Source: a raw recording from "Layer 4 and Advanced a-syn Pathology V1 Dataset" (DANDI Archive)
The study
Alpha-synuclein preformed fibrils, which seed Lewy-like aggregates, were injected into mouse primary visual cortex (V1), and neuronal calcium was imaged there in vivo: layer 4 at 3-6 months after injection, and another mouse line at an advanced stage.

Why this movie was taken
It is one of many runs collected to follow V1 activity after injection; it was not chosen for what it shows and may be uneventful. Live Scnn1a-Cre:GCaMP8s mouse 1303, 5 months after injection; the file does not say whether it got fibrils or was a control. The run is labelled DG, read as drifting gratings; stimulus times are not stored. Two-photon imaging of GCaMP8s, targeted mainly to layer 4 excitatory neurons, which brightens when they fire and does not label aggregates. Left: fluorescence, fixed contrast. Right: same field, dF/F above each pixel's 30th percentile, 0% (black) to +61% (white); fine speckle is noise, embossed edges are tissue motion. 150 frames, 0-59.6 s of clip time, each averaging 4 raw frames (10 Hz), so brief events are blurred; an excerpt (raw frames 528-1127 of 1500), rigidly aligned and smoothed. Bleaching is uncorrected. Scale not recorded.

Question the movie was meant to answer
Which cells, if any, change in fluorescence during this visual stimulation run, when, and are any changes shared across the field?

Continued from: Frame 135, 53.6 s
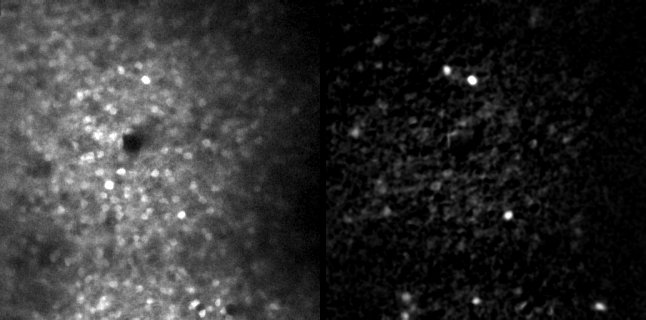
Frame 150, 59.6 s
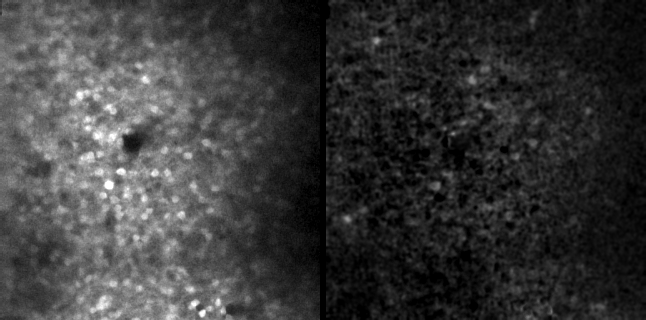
The strongest layer 4 responders wind down unevenly over the final six seconds, with renewed bouts along the way, and no comparably intense group replaces them. Of the pair above the vessel, one fades to about 25% above baseline by 54.8 s, then relights to about 50% at 56.0-56.4 s and is lost by 58.0 s. The other declines slowly from 45% at 54.4 s to about 37% at 56.4 s, drops at 56.8 s, and keeps a weak signal to the end. Such long, stepped declines fit tapering spiking with fresh bursts. The neuron below the vessel weakens by 55.6 s, relights at 57.6 s and fades by 58.4 s, consistent with a smaller burst. A soma in the upper well-labelled corner jumps to about 53% at 56.4 s, and one at the well-labelled edge is brightest near 58.8 s.

Neuropil hovers 1-4% below baseline from 54.0 to 54.8 s, rises to 10% at 56.0-56.4 s, drops abruptly to 3-4% below at 56.8-57.2 s, and rises again by 59.6 s. These shared swings are no larger than earlier ones and are as fast as GCaMP8s allows. The run therefore shows cell-specific, staggered activity most securely, and shared swings whose neural origin is likely but unproven. Neither can be tied to gratings or alpha-synuclein here.

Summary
Layer 4 excitatory neurons in V1 receive thalamic visual input, excite one another and drive layer 2/3, under local inhibition. When they spike, calcium enters and GCaMP8s brightens. Over this minute, small groups of somata took turns being active for about one to several seconds while most neighbours added no clear signal. One neuron nearly doubled its fluorescence at 10.0 s and faded slowly through 13.6 s. Others followed at 23.6, 30.4, 35.2-35.6 and 38.8-39.6 s. At 42.8 s about six well-labelled-side neurons were active together, and all were active again at 45.6 s, four of them after falling quiet. The richest episode ran from 45.6 to about 49 s, when about a dozen somata and the neuropil rose together and the active set changed. Another strong group, including two neighbours above the vessel, was active at 52-54 s and wound down unevenly by the end. The neuropil swung between about 9% below and 24% above baseline, with highs near 0.0, 2.0, 9.6, 46.4 and 52.4-53.2 s and deep lows at 21.2, 29.6, 42.0 and 50.4 s. Its swings do not follow the tissue's small sideways displacements, and its falls are no faster than GCaMP8s allows, so synchronous neural input is their likeliest cause.

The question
The movie answers this partly. Individual neurons clearly change at staggered times. Compact somata exceed or outlast the haze at 10.0-11.2, 35.2-36.0, 38.8-39.6, 42.8-49.6 and 52.0-53.6 s, several brightening in raw fluorescence too. Changes are also shared across the field: neuropil is 15-24% above baseline at 0.0, 2.0 and 45.6-47.6 s, and 7-9% below it at 21.2, 29.6 and 42.0 s. Sideways motion does not explain them, and the dark pits are mostly resting-bright cells that brighten proportionally less. A focal change or a fluctuation in overall image brightness is not fully excluded, since the vessel lumen and poorly labelled tissue follow along. The uneven fading from upper to lower tissue near 48 s is the shared change least like an overall brightness fluctuation. Similar swings occur in other mice, including one recorded without stimulation, so they need not be grating responses. Without stimulus times or treatment, no response can be assigned to gratings or alpha-synuclein.

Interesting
1. The same set of about six neurons, on the well-labelled side, was active together at 42.8 and 45.6 s, the first time without a matching rise in the neuropil. Shared input or mutual excitation could explain this, as could a repeated stimulus or chance. Confidence is moderate for the co-activation, low for its cause. Across the active cells, immediate neighbours were no more correlated than cells several somata apart, so proximity alone is not the rule. Testing for recurrence over all repeats, after neuropil correction, would settle it.

2. Some somata stayed bright through the 49.6-50.4 s lull, with little sign of movement. Local firing may continue while shared input falls, as a change in arousal might produce. Confidence is moderate for the separation and low for its cause. Pupil and running records, plus a calcium-independent red reference to track focus and brightness, would help.

3. The brightest resting neurons, many near the vessel, rarely rose in dF/F: about 4% of the brightest tenth exceeded 25%, against 21-25% of the rest. In absolute light their changes were as large as those of other bright cells, so a high baseline accounts for much of this. They could express more indicator, be less healthy, or fire steadily. Nuclear filling, targeted electrical recording and later phospho-synuclein staining of the same cells could separate these.

